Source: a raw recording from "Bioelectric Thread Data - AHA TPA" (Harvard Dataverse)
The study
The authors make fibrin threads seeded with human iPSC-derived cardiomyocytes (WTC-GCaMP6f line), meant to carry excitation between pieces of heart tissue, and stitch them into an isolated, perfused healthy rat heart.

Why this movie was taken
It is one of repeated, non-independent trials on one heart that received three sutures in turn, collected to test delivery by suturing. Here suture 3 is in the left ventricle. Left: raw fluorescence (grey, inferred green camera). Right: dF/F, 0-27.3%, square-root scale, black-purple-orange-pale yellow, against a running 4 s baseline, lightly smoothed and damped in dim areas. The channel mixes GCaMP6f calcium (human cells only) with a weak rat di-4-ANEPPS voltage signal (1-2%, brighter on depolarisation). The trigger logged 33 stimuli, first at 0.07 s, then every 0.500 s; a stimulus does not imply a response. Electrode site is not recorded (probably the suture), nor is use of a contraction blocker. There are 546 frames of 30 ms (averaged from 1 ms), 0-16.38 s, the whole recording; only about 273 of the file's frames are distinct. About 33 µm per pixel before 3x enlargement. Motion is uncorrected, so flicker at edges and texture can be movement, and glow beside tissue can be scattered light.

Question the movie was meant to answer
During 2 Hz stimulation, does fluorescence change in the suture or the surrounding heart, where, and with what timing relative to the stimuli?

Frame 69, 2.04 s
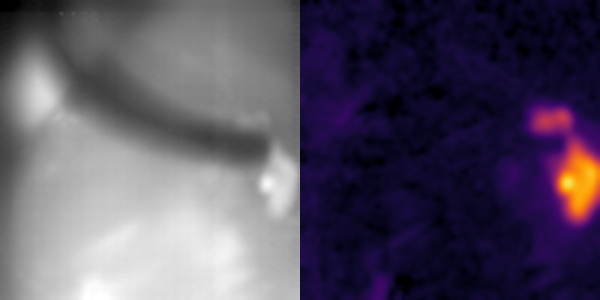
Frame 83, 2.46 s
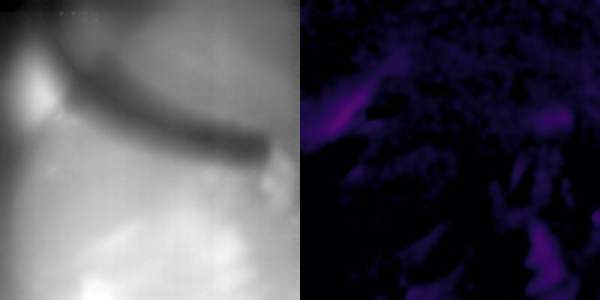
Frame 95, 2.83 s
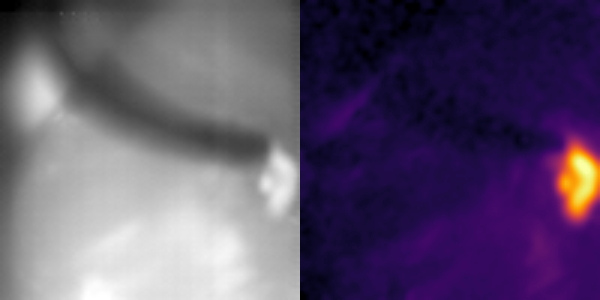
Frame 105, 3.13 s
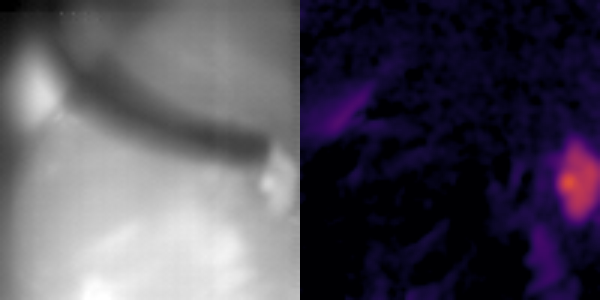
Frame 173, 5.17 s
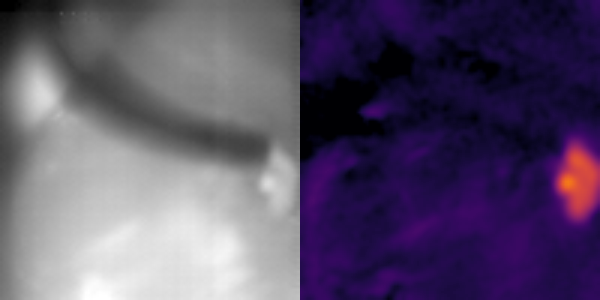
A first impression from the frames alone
A satellite cluster fires on only two suture beats, those with the latest upper-end onset. Seen: a two-lobed cluster brightens to about 7% near 1.9 s and again near 8.9 s and shows in the raw image, but stays silent on the other beats. Both events belong to the second beat of a group (stimuli at 1.57 and 8.57 s), where the upper end turns on late. In the similar second beat after 10.57 s the upper end is already bright at 10.73 s, earlier than the stage seen at 8.72 s, and the cluster is silent. Size and smooth decay favour GCaMP6f-bearing human cells over movement. Inference: a weak bridge may conduct only when activation arrives late enough for the cluster to have recovered. Alternatively, excitation on those beats may take a different, slower route, or the cluster may fire spontaneously. The events are 7.0 s apart, but 15.87 s shows no third one, which weakens a regular 7 s rhythm.

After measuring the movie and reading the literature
A small satellite cluster fires only rarely
Beside the main patch of human heart cells stitched onto a rat heart, a small separate cluster lit up on only 3 of 62 measured patch beats in three paced recordings, and why it did so on those beats is unknown: a late start of the main patch is not by itself the switch.

The test my own reading most needs came out against it: across all 3 satellite events, firing is not significantly locked to the stimulus (P = 0.24). Histology and 1 ms timing could not be done. The cause therefore stays open.

What is seen is solid. The stitched human cells form a bright patch, and just above it sits a small two-lobed satellite. In this movie it fired on 2 of 20 patch beats, peaking at 1.92 and 8.94 s, 51 robust sd above noise after patch glow was removed, with half-decay of about 0.2 s. It is visible in the raw panel, is not saturated, and is not produced by duplicated frames. Averaging 1 ms frames to 30 ms could not create a local transient, but it blurs order: differences under about 30 ms rest on interpolation. Over three paced movies of this field it fired on 3 of 62 measured beats: 2/20, 0/20 and 1/22.

The first reader is right that both events fell on the two latest upper-end onsets (109 and 112 ms) of this movie. Does lateness explain them? As a strict rule, no: in 025 the satellite fired on an ordinary 76 ms beat, and in 026 a 119 ms beat left it dark. These are one event and one beat. Three more silent beats at 105-107 ms are just short of the firing values. A pooled within-movie test still leans towards lateness (P = 0.045), driven by the events that suggested it. A weak bias is possible; a recovery gate is not shown.

Other small sites also fire rarely. The patch's left spur fired three times here, once in 026 and once in 025, at 263-302 ms after the stimulus in the 2 Hz movies (4 events, P = 0.002). A tiny spot beside the satellite fired twice here, one overlapping the satellite's decay, and three times in 025, with no stimulus locking (P = 0.37). The satellite followed a spur event on the next beat in only 2 of 5 cases.

The rat heart beats independently every 0.331 s and does not set the satellite's timing. I infer, at about 45%, a marginally linked island of human cells; the record notes cell shearing. Spontaneous firing (28%) and marginal capture by the lead (14%) remain live. The quiet unpaced movie 018 is weak evidence because its framing differs.

No source paper was found. PMC7523067 already shows graft regions uncoupled from one another with beat-to-beat variation; what is left as new is one rarely firing satellite on one acutely stitched thread, in one heart.

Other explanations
(1) Late-arrival gate (first reader): not supported as a strict rule. The counterexamples are few: one event on an ordinary 76 ms beat in 025 (1 of 3 events), and one silent beat later than either firing beat (119 ms in 026); three more silent beats at 105-107 ms lie just below 109 ms. In its favour: a pooled permutation within movies gives P = 0.045, driven by the two events that prompted the idea. Absolute latencies at 1.5 and 2 Hz may not be comparable. Recovery of the cluster itself is an awkward cause, since it had been quiet for seconds and never fires on first beats after long rests. A probabilistic bias is not excluded. About 10%.
(2) Spontaneous firing: the nearby spot fires at scattered stimulus phases (5 events, P = 0.37) and the cluster's 3 events are not jointly locked (P = 0.24). Against: 14-cycle spacing, 025 onset with the upper end, quiet 018. About 28%.
(3) Direct marginal capture by the pacing lead: the dark band is absent in unpaced 018 and may be the electrode (inference); right lobe and upper end start together in 025 within frame resolution. The 205 ms latency fits poorly. About 14%.
(4) Movement, scattered glow, averaging or display processing: size, shape, smooth decay, presence in the raw panel and absence on otherwise similar beats argue against. Under 3%.

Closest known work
Nearest: PMC7523067 (opened in passages): GCaMP3 hESC-cardiomyocyte grafts in guinea pig hearts, with regions uncoupled from host and from each other and activation varying beat to beat. Left as new: only the setting (an acutely stitched fibrin thread) and one rarely firing satellite.
PMC12477673 (opened in passages): engineered tissues acutely implanted in rabbit heart, intermittently entrained at 2:1-4:1; modelling supports field effects. Different: host-to-graft, regular ratios.
PMC4498815 (opened in passages): epicardial GCaMP3 human patches on rat heart, uncoupled from host; several graft regions in some hearts. No intermittent island in the passages read.
PMC6004416 (abstract only): human cardiomyocytes on fibrin microthreads in vitro; no heart.

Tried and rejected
Rejected: strict late-onset gate (counterexamples in 025 and 026, though pooled P = 0.045); regular 7 s rhythm (none near 15.8 s, one event in 025, none in 026); rat beat as trigger; patch glow (regressed out); duplicate frames and saturation; spur-then-satellite as a rule (2 of 5). Failed for my own reading: stimulus locking of all 3 events (P = 0.24). Withdrawn as below frame resolution: lobe order in the main movie. The right-lobe lead in 025 (about 70 ms at half height) is resolved but is one event.

